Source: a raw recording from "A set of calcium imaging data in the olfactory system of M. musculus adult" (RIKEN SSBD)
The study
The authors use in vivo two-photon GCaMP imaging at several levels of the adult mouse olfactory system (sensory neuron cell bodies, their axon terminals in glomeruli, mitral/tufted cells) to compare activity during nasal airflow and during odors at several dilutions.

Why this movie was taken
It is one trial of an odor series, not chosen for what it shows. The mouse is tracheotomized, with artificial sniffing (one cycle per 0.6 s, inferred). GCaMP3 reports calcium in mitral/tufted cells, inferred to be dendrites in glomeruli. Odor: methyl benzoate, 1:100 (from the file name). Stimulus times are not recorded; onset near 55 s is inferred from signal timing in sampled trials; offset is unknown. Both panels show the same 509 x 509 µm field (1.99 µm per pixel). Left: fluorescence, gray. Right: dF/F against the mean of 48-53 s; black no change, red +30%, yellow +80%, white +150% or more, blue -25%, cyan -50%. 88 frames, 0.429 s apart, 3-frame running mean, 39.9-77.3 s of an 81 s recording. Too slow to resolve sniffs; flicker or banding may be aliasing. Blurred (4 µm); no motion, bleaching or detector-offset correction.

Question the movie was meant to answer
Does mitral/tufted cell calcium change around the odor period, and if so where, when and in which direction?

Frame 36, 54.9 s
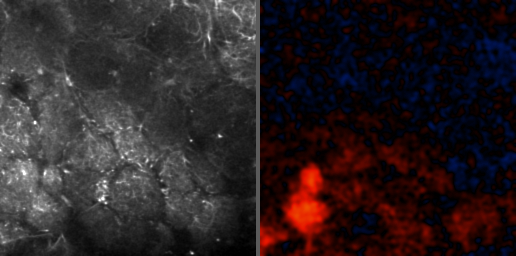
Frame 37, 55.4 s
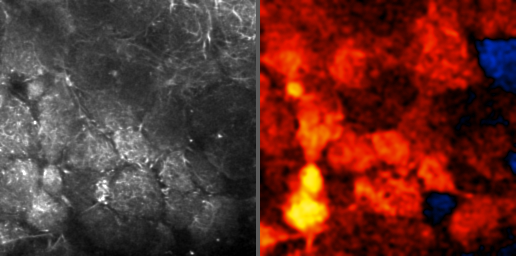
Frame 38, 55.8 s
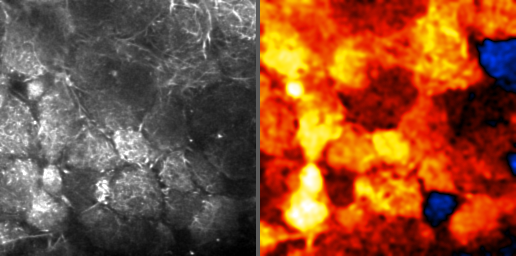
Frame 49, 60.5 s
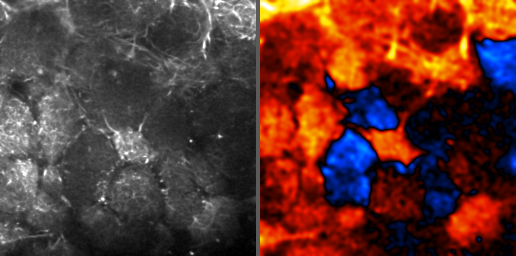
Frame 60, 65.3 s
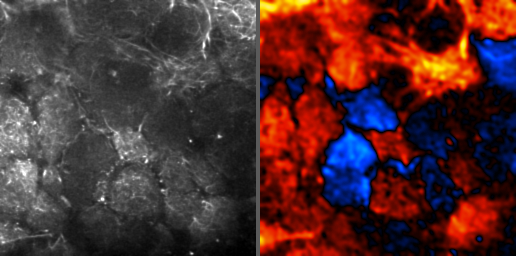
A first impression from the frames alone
Suppressed glomeruli form two kinetic classes: fast-on/fast-off with overshoot, and slow-on/slow-off. Seen: the edge domain and the small near-half glomerulus are below reference by 55.4 s, the first frame of broad excitation. Both cross to above reference within about a second of the 67.4 s switch. The two central domains are still raised or near reference at 55.8 s and turn negative only at about 57-58 s. They then stay 20-35% low well past the switch, one of them to the last frame. Onset speed and offset speed therefore go together. Inference: two mechanisms are plausible. Fast suppression that follows the odor fits receptor antagonism, lost airflow drive or feed-forward inhibition, with rebound on release. Delayed suppression that outlasts the odor fits slow presynaptic (GABA-B or dopamine) control of sensory axons, receptor adaptation or after-hyperpolarization. The notes treat suppression as one phenomenon with local variation. Only four domains support the split here.

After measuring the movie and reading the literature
Some briefly excited glomeruli stay quiet after odor
In one imaged patch of a mouse's olfactory bulb, two areas went quiet as an odor began and rebounded when it apparently ended, whereas most areas with a sniff-linked rhythm that the odor first excited later fell below their starting level and lost that rhythm for several seconds, in all three trials.

What cannot be shown comes first: the cause. There is no axon imaging, drug, blank trial, stimulus trace, second odor or second animal. The strict claim that onset and recovery speed go together fails: across tiles the link is weak (rho 0.19), and 21 of 59 late-onset tiles recover promptly.

The contrast between the named domains is real in all three trials. Mitral/tufted signal in the edge domain and the small near-half domain falls at 55.4-55.8 s, recovers at 67.0-67.8 s and overshoots by 14-22%. The two central domains fall below baseline at 56.7-59.7 s and remain low after the switch. B returns at about 74-76 s; A had not returned by 77.3 s. Drift and repeated frames do not explain this, and the three-frame average cannot create the multi-second difference.

The slow domains are first excited, by 18-36% in A and up to 103% in B, in their own outlines. Their late onset is therefore the moment excitation gives way, not a clean measure of inhibitory latency.

Before odor, several glomeruli flicker at 0.66 Hz, where an inferred 0.6 s sniff would alias. In A the amplitude falls from 2.3-2.7% to 0.3-0.5% during odor and at most 0.2% after. In the edge domain it falls to 0.7-1.1% and is then 3.0-3.1%, so sniffing had not stopped. The small domain, however, loses little.

I then segmented the field without picking domains. Of 8 sniff-coupled segments that were excited, 7 undershot afterwards and 6 lost at least half their coupling; the eighth rose. Of 3 never-excited segments, from only two domains, none lost coupling and all overshot. Finer and coarser segmentations gave 8 of 12 and 6 of 8. Excitation alone is a poor predictor: 13 of 50 excited segments undershot and 22 ended raised. Among excited segments without sniff coupling, 6 of 42 undershot. A resting drive that can be lost may matter more.

Loss of sensory drive by adaptation and inhibition within the bulb are about equally likely for the slow pattern. Habituation of glomerular responses has been traced to the periphery, but complex output types absent from input have also been reported. For the fast pattern, lower receptor drive and feed-forward inhibition are not separated.

The nearest paper opened, PMC8474650, already reports suppressed and mixed-polarity output glomeruli. What I did not find in the passages read is the lasting loss of sniff coupling after excitation. The probable source paper could not be opened. The counts describe one field and one odor only.

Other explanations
Bulbar inhibition for the slow pattern (presynaptic GABA-B/dopamine, M/T self-inhibition or after-hyperpolarization), about 40%, effectively level with the favored cause. For: delayed onset, glomerular borders; complex types seen in M/T output but not in input (PMC8474650). Against: more than 10 s in A is long for GABA-B alone (inference). 
Feed-forward or lateral inhibition for the fast pattern, about 40%. For: starts within the smoothing window of the general excitation; coupling in the small domain persists. Against: M/T calcium suppression was nearly always matched by glutamate suppression (PMC8059884). 
Two kinetic classes of one suppression process (first reader), about 15%. For: the four named domains. Against: weak tile correlation, and excitation masks latency in the slow group. 
Airflow change rather than odor offset at 67.4 s, about 10%. For: no stimulus trace. Against: edge coupling 3.0% after the switch versus 2.8% before odor. 
Artefact of imaging or averaging as the source of the contrast, about 3%: shifts at most 0.6 px, opposite signs in the same frames, three trials agree. Contamination from neighbors could add to the early peaks, but frame 36 of trial 3 shows the domains' own outlines.

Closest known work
Nearest: PMC8474650 (opened, passages). M/T glomeruli by two-photon: 62 of 500 measurements complex, including suppressed (9), off then suppression (2), on and off (28), polarity change over repeats (18); not seen in input. Left as new: loss of sniff-linked signal after odor in previously excited, sniff-coupled units, beside units that rebound. 
PMC8059884 (opened, passages): glutamate on M/T dendrites, 7.2% pure suppression and 3.5% biphasic of 748 pairs. Same two types; differs in short odors and an analysis window ending 500 ms after offset. 
PMC4585128 (opened): 30 s odor reduces M/T glomerular odor responses for minutes, attributed to OSN adaptation; baseline and sniff coupling not addressed in the passages read. 
PMC13116878 (opened): basal glomerular activity depends on OSN spiking and airflow; no suppression kinetics in the passages read. 
PMC7335155 (opened): OSN mixture antagonism; inhibitory responses easier to detect in glomeruli than in cell bodies. 
PMC4219419, PMC3610170, PMC5890244: opened by keyword only; nothing matching in those passages.

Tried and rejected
Strict two-class split with coupled onset and offset: weak correlation and late-onset, early-recovering tissue. 'Excited glomeruli are left depressed' as a general rule: only 13 of 50 excited segments undershoot. Tile enrichment of post-odor suppression in excited tissue (519 of 535, 543 of 561, 599 of 617): dropped as evidence, since 91-94% of all tiles were excited, and 15-16 never-excited tiles per movie also scored as suppressed, some in the unreliable dark corner. High-pass SD and 7-frame residuals as flicker: B's steep rise inflates them (1.6-1.9% post), so a 0.66 Hz fit with neighboring frequencies was used; B's loss therefore depends on the method, A's does not. A third fast sliver at the right edge (252,165) follows the fast time course, but its flicker is noisy and it is not counted. 
Could processing have produced it? The 3-frame mean (1.3 s) smears onsets, so differences under about 1 s are not used; it also shrinks the sniff alias, so only relative changes are read. Scan-line phase was not corrected. A change in sniff rate would move the alias, but the edge domain shows 0.66 Hz in the same frames. The excerpt ends at 77.3 s, so A's recovery is unknown. No offset correction affects percent size, not sign.

